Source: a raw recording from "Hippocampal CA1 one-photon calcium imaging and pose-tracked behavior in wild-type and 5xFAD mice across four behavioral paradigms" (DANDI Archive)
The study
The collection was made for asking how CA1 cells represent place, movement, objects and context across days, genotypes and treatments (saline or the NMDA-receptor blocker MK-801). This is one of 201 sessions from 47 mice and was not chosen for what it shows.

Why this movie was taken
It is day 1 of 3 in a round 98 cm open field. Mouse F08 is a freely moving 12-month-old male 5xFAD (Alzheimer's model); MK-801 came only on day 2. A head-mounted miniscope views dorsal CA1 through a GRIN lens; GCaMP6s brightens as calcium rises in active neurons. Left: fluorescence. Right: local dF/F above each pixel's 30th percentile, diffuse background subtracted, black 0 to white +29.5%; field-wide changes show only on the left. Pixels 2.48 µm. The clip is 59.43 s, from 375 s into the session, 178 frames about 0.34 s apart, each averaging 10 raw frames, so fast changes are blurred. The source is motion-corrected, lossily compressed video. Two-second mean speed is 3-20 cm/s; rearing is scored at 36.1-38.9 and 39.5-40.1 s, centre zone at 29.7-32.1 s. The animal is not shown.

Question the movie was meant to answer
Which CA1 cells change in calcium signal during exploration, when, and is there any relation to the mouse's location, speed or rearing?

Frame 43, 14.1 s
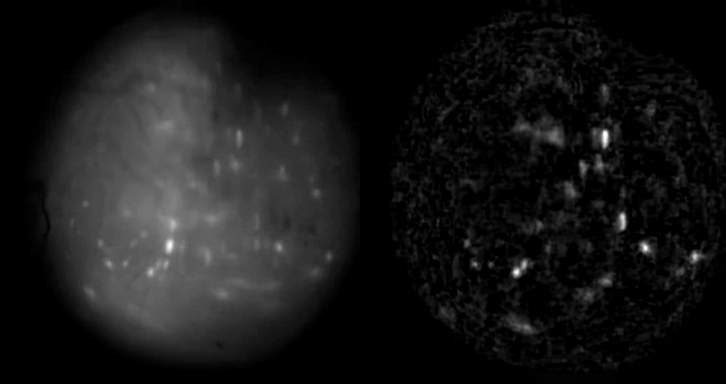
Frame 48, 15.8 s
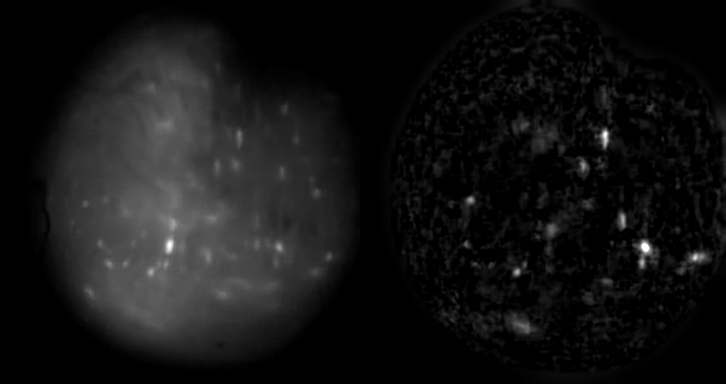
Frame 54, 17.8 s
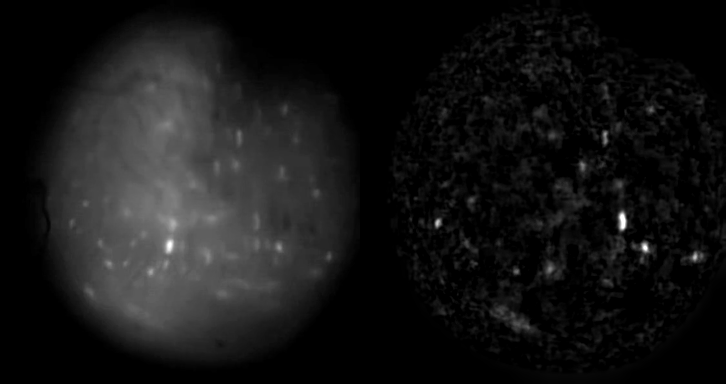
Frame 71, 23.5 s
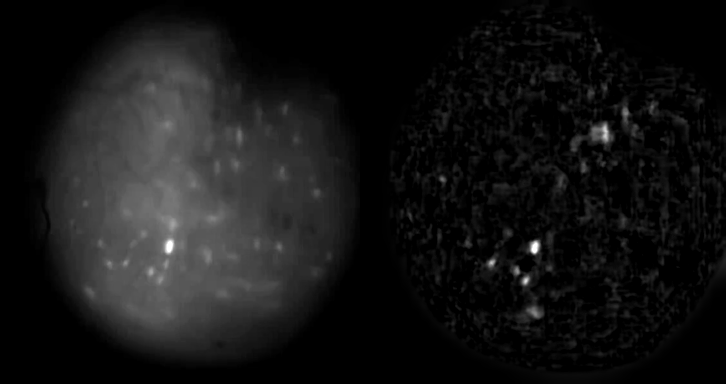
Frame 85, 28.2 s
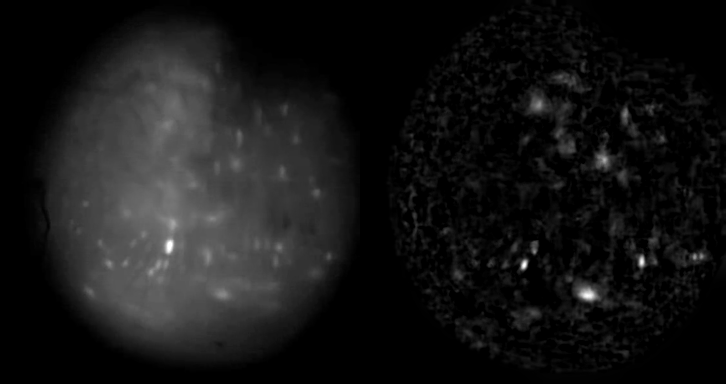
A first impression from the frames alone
A darker-sector group of about four sources, not just a pair, appears at 13-18 s and again at 55-59 s. Seen in frames: at 14.1-18.5 s the strong elongated cell is accompanied by the known 85 µm partner. A small source nearer the margin is also active, and a faint elongated source lies farther out. All four positions are active again by 59.4 s; the margin source is visible from about 54-55.7 s and the outer one is clearly stronger. The earlier notes tracked only the strong cell and its partner. In between, at 23.5 s, the strong cell is active with its immediate flank while the other members are faint or absent, so the strong cell does not simply drag the rest along. The brightest raw cell is quiet during the first episode and saturated during the second, and other darker-sector cells do not join, which argues against a field-wide gain change. Established: CA1 cells with overlapping fields are co-active each time the animal visits. Inference: this could be one place revisited, a recurring assembly, or a tilt or focus change that favours this part of the sector. The group was chosen by eye from two episodes, and the summary already found that about one pair in eight passes a pair test.

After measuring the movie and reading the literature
Small hippocampal cell group co-activates again two days later
In one mouse, four spots in a small region of the hippocampus (one of them only weakly the first time) brightened together twice within a minute, and in the one later recording of the same spots, two days on, they again rose and fell together more than neighbouring spots, although fast changes were linked in only half of that recording and the cause is untested.

First, what could not be tested or failed. Position, heading, the rest of the session and day 2 are not available, so the cause is untested. The day-1 clip alone does not prove a group: it was picked by eye, and the best quartet in time-shifted data reaches similar correlation (0.49-0.74 against 0.63). On day 3 the link between fast changes is present in the first half (0.35) and absent in the second (0.08, p=0.39).

What is seen: in the dim sector of the field, a strong elongated cell (A) and sources about 90 (B), 134 (C) and 117 µm (D) away brighten together at 12-18 s and again from 54 s until the clip cuts them off. Of 118 sources, 5 rise more than 5% in both episodes: these four and A's flank. The overlap count alone is not significant (p=0.16), C is weak in the first episode, A's first rise is not exceptional for A, and other cells join each time.

Simple artefacts do not explain it on day 1. Motion predicts changes of at most 2.3%, and the group does not follow brightness, sector contrast or other sector cells. Members start up to 3 s apart, in a different order each time, and A rises without B and D at 23 s.

In 1 of 1 later movie of these cells, with positions fixed in advance, mean pair correlation is 0.71, above every sampled quartet of other sector sources (maximum 0.55). It stays at 0.46 after removing shared sector and field components, in both halves (0.35, 0.56), and there are 3 joint rises against 0.63 expected (p=0.018). Two of three far-off partners from day 1 do not follow it.

Could processing have made this? Averaging 10 frames blurs onsets and, with slow GCaMP6s, raises correlation; lossy compression may add texture; the excerpt cuts off the second episode. Background subtraction is not the cause, since plain left-panel intensity gives 0.58 and 0.65. One-photon projection mixes depths, so crosstalk, above all between A and D, remains possible.

A plain return to one place fits poorly: the zones differ, and the rest of the field does not repeat (r=-0.34). Shared input or tuning is my inference. Stable spacing of correlated CA1 pairs over days is known (PMC11653891), while two-photon work finds no local clustering of CA1 place cells (PMC12933062). What is new is one example in one mouse, and nothing here links it to genotype or MK-801.

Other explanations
1. Same place revisited with overlapping place fields: about 15%. For: both onsets occur in or just after time by the wall. Against: episode 1 is mostly middle zone (13.0-22.2 s), episode 2 wall (51.2-59.4 s); the field as a whole does not repeat (r=-0.09; -0.34 without the group). The deciding test, position and heading, cannot be run here.
2. Focus or tilt change in the darker sector: about 10%. For: on day 3 the group follows sector contrast gain (r=0.82) and other sector cells (0.60). Against: on day 1 0.15 and -0.17; day-3 correlation survives removal of one or three sector components in both halves (0.35-0.60).
3. Out-of-focus crosstalk, shared neuropil, or D being a process of A: about 10% for the whole group, higher for A-A2 and A-D (A-D has the largest day-3 derivative r, 0.55). Against: focal spots, lags, dissociation at 23 s. Not excluded: this is one-photon and the anatomy is not shown.
4. Chance and selection by eye: cannot be excluded from day 1 alone; unlikely given day 3, which was not used to choose the group.
5. Speed: day-1 r=0.08, day-3 r=0.49; not a common driver, but may contribute on day 3.

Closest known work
NEAREST: PMC11653891 (opened at passages): miniscope CA1 on consecutive days; spacing of correlated pairs stable in 83% of baseline recordings, as summary statistics. Same: one-photon CA1, correlated pairs over days. Differs: C57BL/6J mice, no individual local group followed. What is left as new is only one followed group in one aged 5xFAD mouse.
PMC8376248 (opened at passages): visual cortex ensembles keep most members up to 46 days. Same: persistent co-activity. Differs: two-photon, cortex, head-fixed.
PMC12933062 (opened at passages): no local clustering of CA1 place cells by two-photon imaging in freely moving mice; cites earlier reports of clusters and warns of signal bleed-through. Bears against a general local clustering.
PMC7616439 (opened at passages): CA1 coactivity structure in spike trains changes with memory; no imaging in the passages read.
PMC8775446 (opened at passages): CA1 miniscope place cells; no assembly result in the passages read.
PMC9209472 (opened at passages): day-to-day stability of single CA1 cells.
PMC4749549 (abstract only): CA1 ensembles drift over weeks. PMC12517686 (abstract only): 25 ms synchronous ensembles.

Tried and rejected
Registration motion, repeated frames, global brightness and sector gain as causes on day 1: rejected. The annulus or background subtraction as the source of the correlation: rejected, as it stays without them. Group exclusivity: rejected. General local clustering: mean r at 25-60 px only 0.05 raw, 0.02 on derivatives on day 1. Persistence of pair correlations from day 1 to day 3 is general but weak (rank r 0.08 raw, 0.12 derivative; 95% permutation 0.02), group excluded 0.18-0.24 within the sector. Automatic search: of the six best disjoint raw-trace quartets, A2-B-C-D held clearly on day 3 (0.67, p<0.001), one at p=0.04 and four did not; on derivatives the search split the group and three of six quartets held at p<0.02. The first ROI detection missed C and D because its mask was too tight. Not run: CNMF-E, the rest of the session, day 2, position and heading; the data for these are not available here.

